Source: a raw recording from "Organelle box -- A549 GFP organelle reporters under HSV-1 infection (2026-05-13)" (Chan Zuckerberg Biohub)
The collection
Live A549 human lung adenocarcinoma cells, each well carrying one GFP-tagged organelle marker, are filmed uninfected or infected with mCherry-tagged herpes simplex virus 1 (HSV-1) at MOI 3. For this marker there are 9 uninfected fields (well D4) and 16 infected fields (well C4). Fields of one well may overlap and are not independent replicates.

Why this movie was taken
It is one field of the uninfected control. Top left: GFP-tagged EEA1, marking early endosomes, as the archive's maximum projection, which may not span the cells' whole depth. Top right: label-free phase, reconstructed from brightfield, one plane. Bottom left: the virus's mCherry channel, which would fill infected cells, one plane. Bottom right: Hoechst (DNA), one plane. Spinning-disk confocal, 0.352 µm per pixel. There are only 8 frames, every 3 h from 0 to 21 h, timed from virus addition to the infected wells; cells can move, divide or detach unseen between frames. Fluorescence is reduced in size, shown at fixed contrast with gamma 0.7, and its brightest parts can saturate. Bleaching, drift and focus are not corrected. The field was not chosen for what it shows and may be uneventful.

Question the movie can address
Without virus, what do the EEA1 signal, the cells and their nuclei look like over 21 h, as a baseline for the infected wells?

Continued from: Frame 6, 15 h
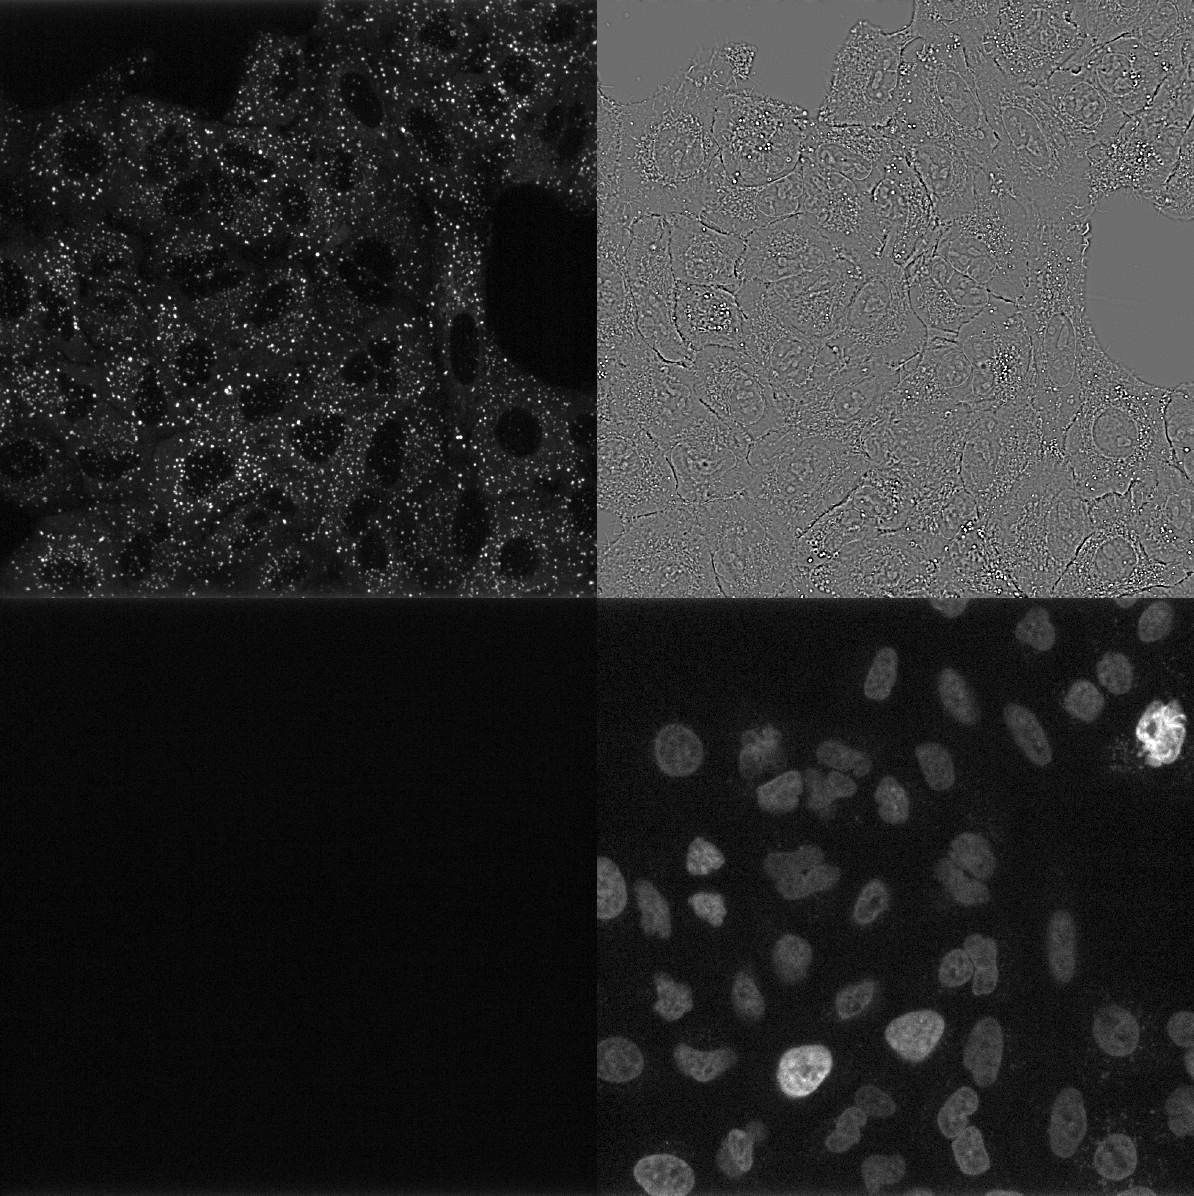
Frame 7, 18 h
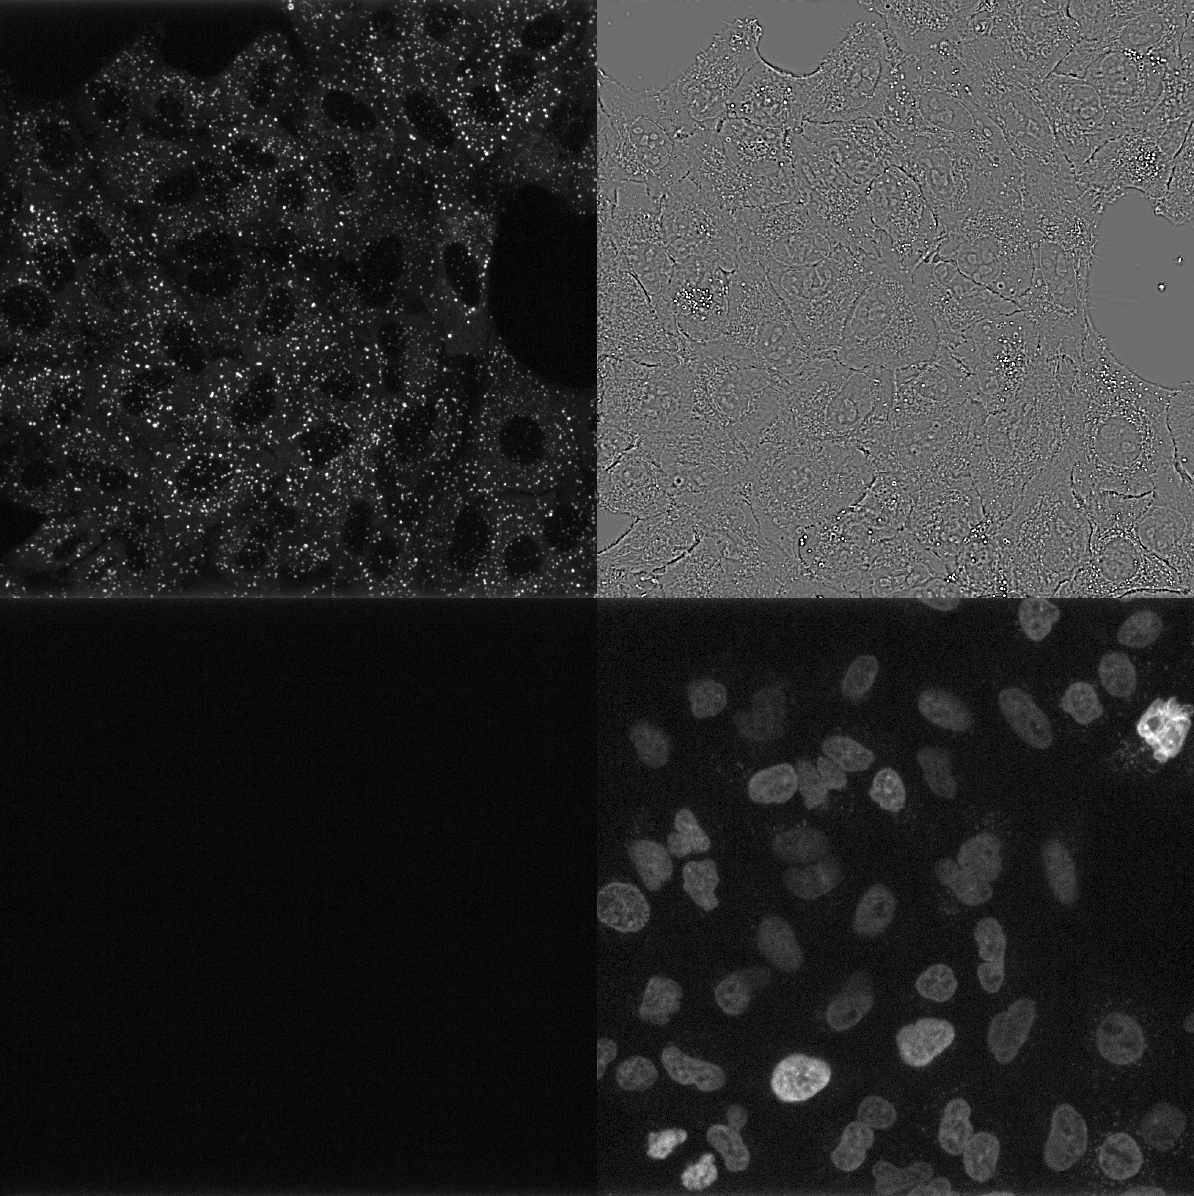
The uninfected island keeps dividing and fills space at its margin. In the lower left of the sheet, a large oval nucleus has been replaced by two compact, Hoechst-dense, irregular ones, probably newly formed daughters of a division missed between frames. The similar pair seen at 15 h has enlarged and dimmed, as expected if chromatin is decondensing in G1, yet both nuclei remain lobed. Irregular shape can therefore last for hours after division.

Near the upper margin, two smaller nuclei replace one large round nucleus, probably another division. One lies in a spread cell that now occupies the area the long protrusion was probing, and EEA1 puncta fill this new cytoplasm.

The former anaphase cell's chromatin now appears as two abutting ovals, and phase shows each with its own outline and internal bodies, probably nucleoli. This confirms two nuclei. Whether they sit in two cells or in one binucleate cell after failed cytokinesis is unresolved, because no complete boundary is visible between them. The very bright nucleus stays coarse and lobed in a spread cell. Interphase EEA1 remains punctate and dispersed, and mCherry absent.

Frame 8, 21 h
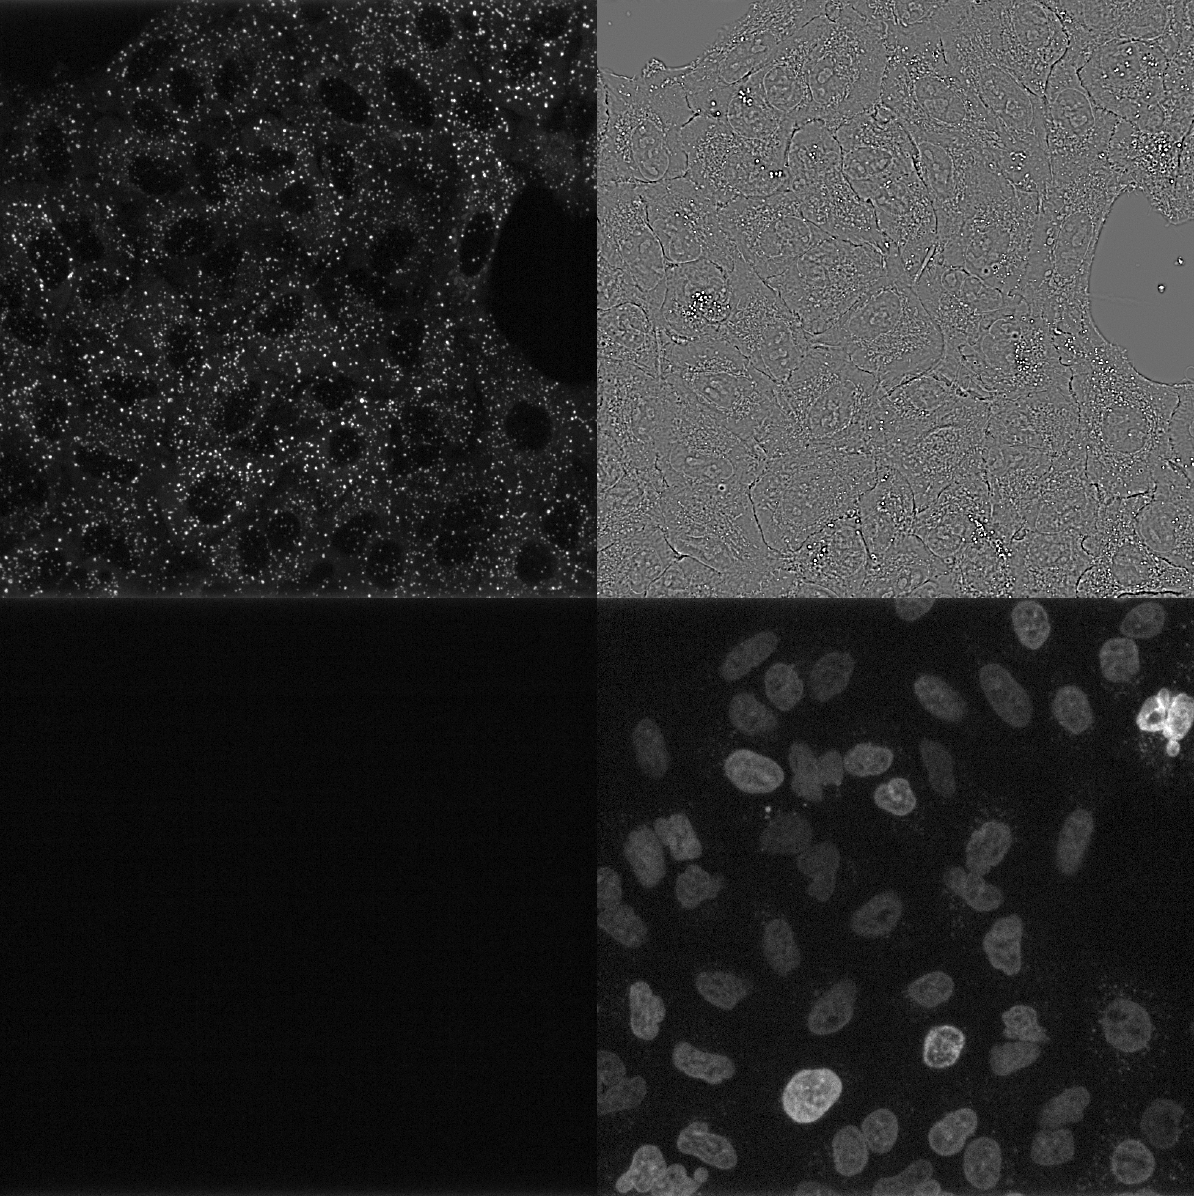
The uninfected island finishes still growing and closing over bare surface. Cells have filled most of the indented upper margin and the small lower-left gap, carrying EEA1 puncta with them, while the large right-hand gap narrows but stays open. In the lower right, two smaller nuclei replace one large oval with about the same total Hoechst signal, probably another unseen division. The compact lower-left pair has enlarged and dimmed but stays lobed, repeating the earlier G1 pattern.

The former anaphase cell's two nuclei have moved apart and barely touch, which favours separate daughters over a binucleate cell, though the boundary is still not clear.

The very bright nucleus has opened into distinct dense lobes with a small round body beside them. Similar lobes and buds were visible from 9 h and its cell is still spread, so rotation or reshaping of a long-lived multilobed nucleus fits at least as well as degeneration; no death is shown. Lower in the sheet, a notched bright nucleus is replaced by a smaller one with rimmed, clumped chromatin; prophase or early death could explain it.

For the baseline, interphase EEA1 remains punctate and dispersed without mCherry, yet division and strikingly irregular nuclei occur without virus.

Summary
EEA1 tethers incoming vesicles to early endosomes, where cargo is sorted for recycling or degradation. In this uninfected A549 island, the compartment stayed punctate and dispersed in interphase cells while the cells divided and spread: puncta rose in number as cells covered more of the field, from about 70% to 93%, but their density per cell area barely changed. By eye, nuclei in the field rose from about 35 at 0 h to over 50 at 21 h, partly by division and perhaps partly by cells moving in. Direct mitoses appeared at 3 h and 9 h; paired smaller nuclei imply others from 9 h onward. Likely new daughters held many puncta but few bright ones. The anaphase cell was already poor in bright puncta before mitosis and still was 3 h later, so the movie does not establish mitotic dimming. Migrating cells bridged the gap to the neighbouring group by 6 h and filled most of the upper margin by 21 h, carrying endosomes with them, though the right-hand gap stayed open. Some nuclei were lobed throughout and others smoothed. One very bright nucleus entered from the field's edge, was already many-lobed at 9 h, and stayed so in a spread cell to 21 h. No mCherry appeared.

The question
The movie answers this well for one field. Without virus, interphase cells hold many discrete EEA1 puncta around dark nuclei in every frame, the cells form an increasingly complete sheet, and mCherry stays at background. Most nuclei are ovals, but lobed forms are present from 0 h and a very bright, multilobed one persists for at least 12 h. So nuclear lobing, or one cell with few bright puncta, cannot by itself indicate infection; no cell death is clearly shown. By 21 h puncta are no finer or sparser, but their peaks are roughly 20% dimmer, mostly lost by 3 h, and nuclear Hoechst is roughly 40% dimmer. A second uninfected field of this well dims similarly and keeps its puncta density, so bleaching, dye loss or dilution by division may contribute; focus and crowding prevent a biological reading. Fields of one well are not independent replicates, and there is no infected comparison here.

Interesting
1. Newly divided cells seem to have few bright EEA1 puncta without having fewer puncta: the 15 h pair has a third to two-thirds of the field's density of bright ones. Partitioning into smaller endosomes, restrained fusion, or low expression in that lineage could explain it. Confidence is low, since the anaphase cell did not change and rounding confounds counts. Full-depth imaging every few minutes, with a PI3P probe and another endosomal marker, would separate these.

2. Young daughters often have lobed nuclei; the compact lower-left pair from 18 h is still lobed at 21 h, while the upper-margin daughter from 12 h is smooth by 15 h. Missegregation or slow envelope reshaping could explain this. Parentage is inferred, so confidence is moderate. Histone and lamin reporters, with and without Hoechst and illumination, would test both causes and dye or light damage.

3. Some cells keep brighter puncta. The compact cell has about two to four times the field's density of bright puncta from 0 to 12 h, keeps them after spreading, and both probable daughters still have about twice the field's density at 15 h. Endosome load or reporter expression may be inherited. Confidence is moderate for persistence, low for cause. Lineage tracking with endogenous EEA1 staining and cargo uptake would distinguish them.

